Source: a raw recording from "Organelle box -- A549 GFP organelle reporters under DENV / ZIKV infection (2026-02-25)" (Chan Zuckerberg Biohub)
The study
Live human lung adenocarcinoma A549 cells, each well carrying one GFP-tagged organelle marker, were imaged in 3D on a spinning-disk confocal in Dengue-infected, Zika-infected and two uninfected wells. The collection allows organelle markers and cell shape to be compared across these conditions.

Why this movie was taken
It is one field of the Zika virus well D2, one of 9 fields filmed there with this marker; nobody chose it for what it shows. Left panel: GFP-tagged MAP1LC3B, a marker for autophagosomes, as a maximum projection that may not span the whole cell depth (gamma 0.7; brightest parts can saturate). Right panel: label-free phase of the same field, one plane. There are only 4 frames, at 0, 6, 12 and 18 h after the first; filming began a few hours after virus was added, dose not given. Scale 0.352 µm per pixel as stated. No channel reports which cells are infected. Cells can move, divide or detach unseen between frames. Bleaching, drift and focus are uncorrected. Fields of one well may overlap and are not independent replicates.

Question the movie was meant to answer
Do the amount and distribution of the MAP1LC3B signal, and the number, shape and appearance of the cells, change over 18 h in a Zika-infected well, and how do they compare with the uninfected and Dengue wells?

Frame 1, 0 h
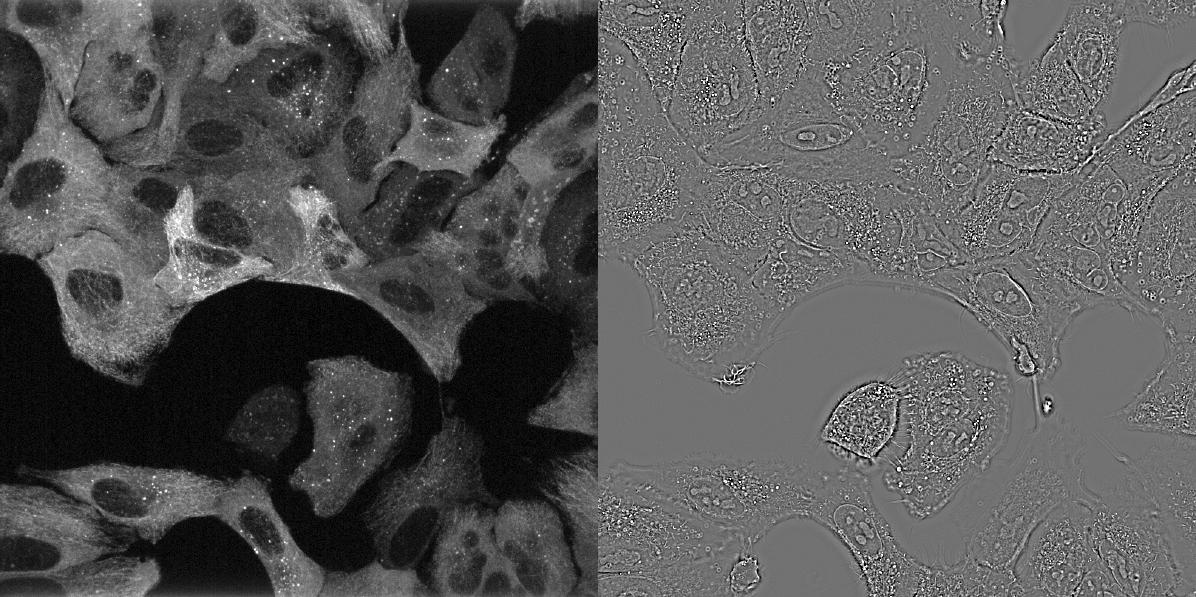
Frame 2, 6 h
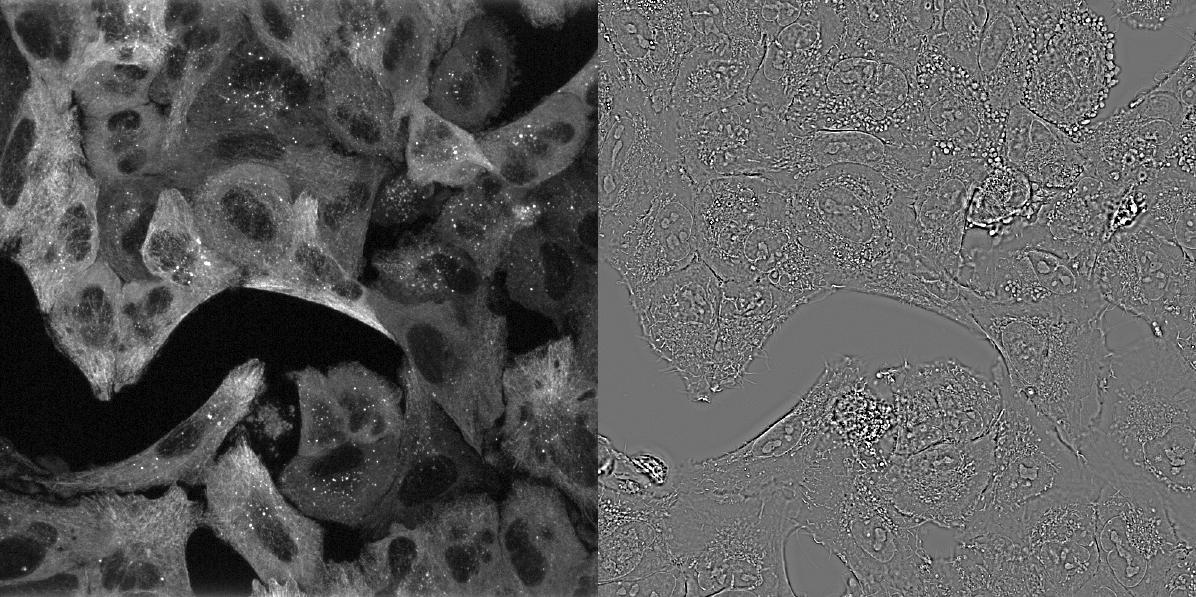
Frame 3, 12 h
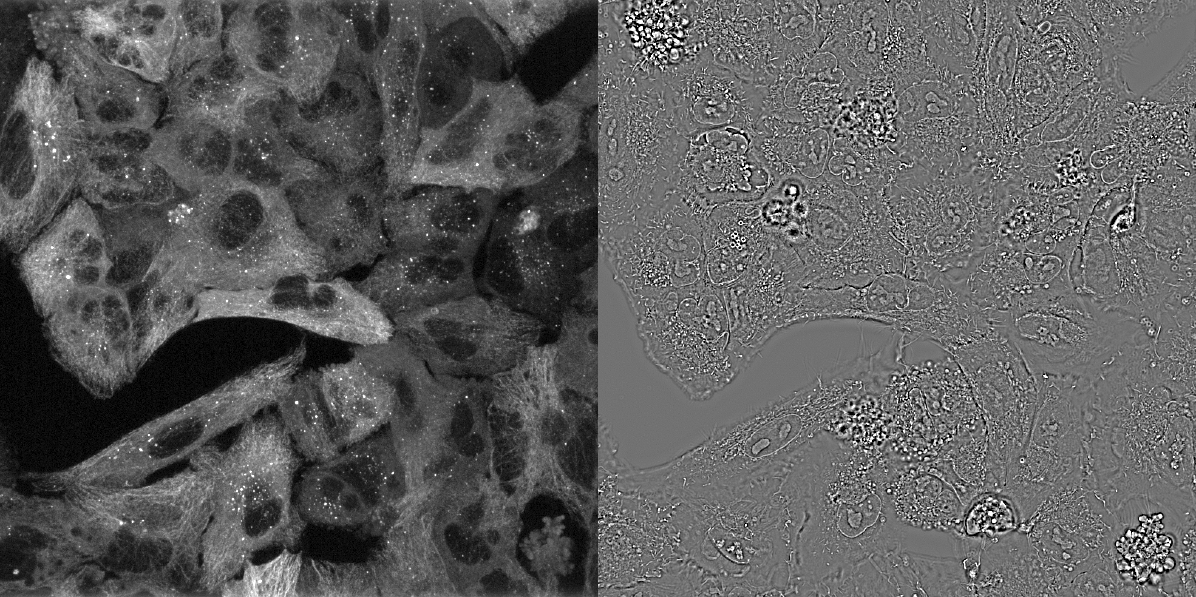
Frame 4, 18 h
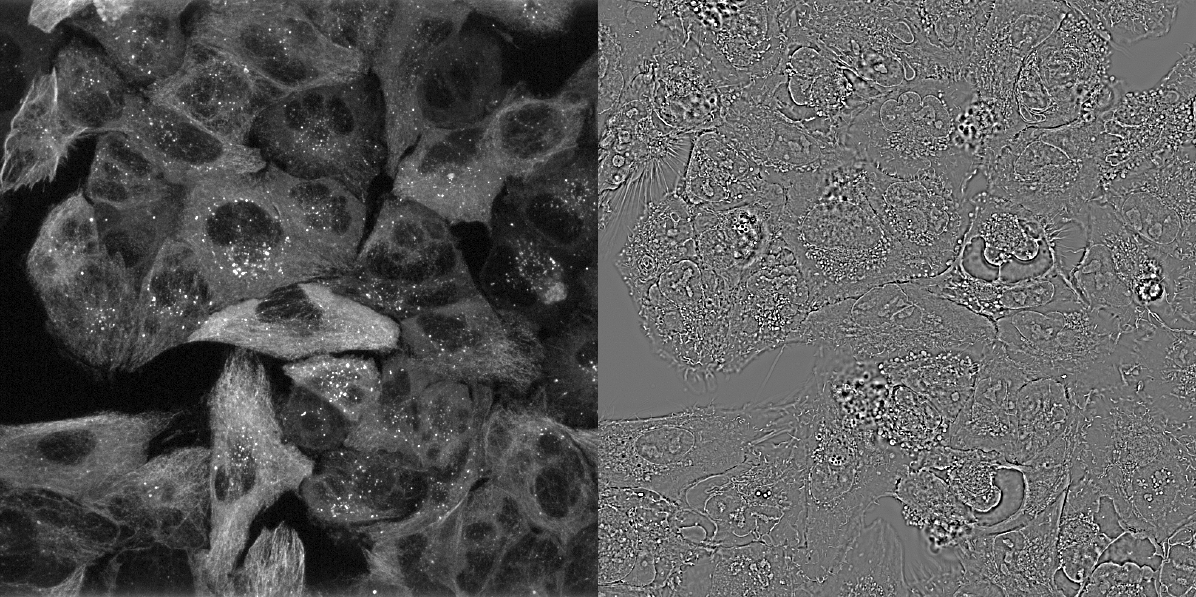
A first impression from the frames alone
Smooth crescent compartments may be cell-in-cell vacuoles, not only virus-induced vacuoles. Frames: at 18 h, phase shows smooth clear crescents curving around or against granular bodies. The lower one lies close to where a compact refractile-bordered body sat at 12 h. The right-hand one is in the region where a cell had rounded up behind a smooth border at 6 h, although cell movement makes that link weak. Established: entotic and engulfing cells hold an inner cell or corpse in a fluid-filled vacuole, and LC3 can be lipidated onto that single membrane. Zika can also cause large ER-derived vacuoles in other cells. Inference: one-sided crescents against one granular body fit engulfment or a shrinking neighbour at least as well as ER vacuolation, which would more often give many vacuoles around a nucleus.

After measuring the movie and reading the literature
Crescents probably vacuoles, not swallowed cells
In a Zika-infected well, two smooth clear crescents appear at 18 h beside granular bodies; large fluid spaces inside single cells explain them better than one cell swallowing another, because similar spaces lie around a cell's own nucleus in other virus-well fields, but neither of these two crescents was proved to be one.

What was not tested comes first: there are no z-stacks, ER label, fluid tracer or viral antigen in these files, and two automatic counts failed. Origin, infection and closure of the spaces are therefore inference.

The first reader saw smooth crescents beside granular bodies at 18 h in a Zika well and suggested swallowed cells. The crescents are real: 2 of 2 appear between 12 and 18 h, about 238 and 178 µm² by hand outline. In the GFP projection they are about 3-7 times brighter than cell-free gaps once the gamma is undone, so they are not bare holes, although the signal may come from cells above or below.

Engulfment is not supported, but not excluded. At the right site an elongated nucleus lies under the crescent, as a host nucleus might, yet it matches by eye a neighbour already present at 12 h, and a thin septum divides the crescent, as two touching vacuoles would. At the lower site cells overlap, the body shows no clear nucleus, and the 12 h refractile body has two possible successors. GFP lines border a similar body in another field, and one rim shows a modest GFP rise; both could favour engulfment.

The better reading comes from other fields. In Zika field 7, one cell keeps granules on the left and nucleus on the right from 12 to 18 h, but ends as a compact island in a clear moat with no second nucleus; two further sites there are probable matches. In Dengue field 3, 5 of 5 enlarged cells have polygonal vacuoles beside recognisable nuclei that were vacuole-free 6 h earlier. Large smooth spaces occur in 3 of 3 other virus-well fields and 0 of 2 uninfected fields, though some in Zika field 4 may lie between cells, and small ambiguous ones exist at 12 h.

I therefore favour large vacuoles within single cells, displacing nucleus and organelles (about 70%), over fluid between cells (15%) and engulfment (13%). For the two named crescents this is by analogy. The virus link is suggestive only: one well per virus, sparser controls, unblinded eye scoring. Computed single-plane phase can exaggerate rims, but the spaces also appear dark in GFP.

No paper accompanies the record. Zika-induced ER-derived vacuolation is well described (opened; also), so this is mostly a new example of a known effect. Only the crescent form and a possible Zika/Dengue difference remain new. The decisive checks are the archive's z-stacks, its NCLN-marked fields (an ER protein, established knowledge), viral antigen, and a blind count over all fields.

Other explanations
(a) Entosis or engulfment, about 13%. For: cup shape, round granular body, elongated nucleus under the right crescent, rounded body near the lower site at 12 h, overlapping cells there, GFP lines round the ZIKV_7 body, modest GFP rise at one rim. Against: the elongated nucleus matches a neighbour present at 12 h; septum; no host nucleus visible in the ZIKV_7 moat cell. Not excluded at the lower site.
(b) Fluid between or under neighbouring cells, or a shrinking neighbour, about 15%. For: some ZIKV_4 spaces are irregular and lie between cell bodies; GFP over the crescents could come from cells above or below. Against: GFP 3-7 times gap level; spaces closed within one cell outline in DENV_3 and ZIKV_7.
(c) Reconstruction or projection artefact, about 2%. Phase is one computed plane, so rim contrast can be exaggerated and closure cannot be judged; GFP is a maximum projection, so its signal cannot be placed in depth. But the spaces are also dark in GFP, a separate channel, and appear in several fields. No averaging over time is involved.
(d) Cause other than virus (culture age, crowding, light, endolysosomal swelling): not excluded. The sparse Dengue field also vacuolates, which argues against crowding alone.

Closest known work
Nearest opened: PMC6971992, a review stating that time-lapse and electron microscopy showed extensive ER-derived vacuoles in Zika-infected cells ending in paraptosis-like death. Same: large vacuoles in virus-exposed cells. Differs: infection and ER origin were tested there, not here; no A549 crescents in the passages read.
PMC7508361 (opened): Zika in human myoblasts, strong vacuolation and ER changes at 48 h. Different cells and method.
PMC9555206 (opened): Zika in neural progenitors, 217 of 247 infected cells vacuole-positive; cites the effect in HeLa cells, fibroblasts and astrocytes.
PMC9431523 (opened): Zika in A549, impedance falls from about 24 h with rounding and detachment; no vacuole passage returned.
PMC5505699 (opened): entosis in adherent epithelial cells, LC3 transiently on the vacuole; no virus. Supports the rival's premise.
PMC5470047 (Monel et al. 2017, primary source): not openable.
PMC8121593 (not opened, abstract): vacuolation of monocytic phagocytes after Dengue exposure.
No flavivirus paper appeared in the entosis search. Left as new: only the crescent or moat form in A549, and a possible Zika/Dengue difference in form.

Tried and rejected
Two automatic detectors missed visible vacuoles; their counts, including a few small hits in uninfected and early frames, are not used. One GFP control box ('open bg left', 33.2) fell on cells and was discarded. Bare open gap rejected for both crescents on GFP level. The 12 h refractile body as the swallowed cell: not established, another clump fits as well. The 6 h rounded cell as inner cell at the right site: not supported by the 12 h frame.

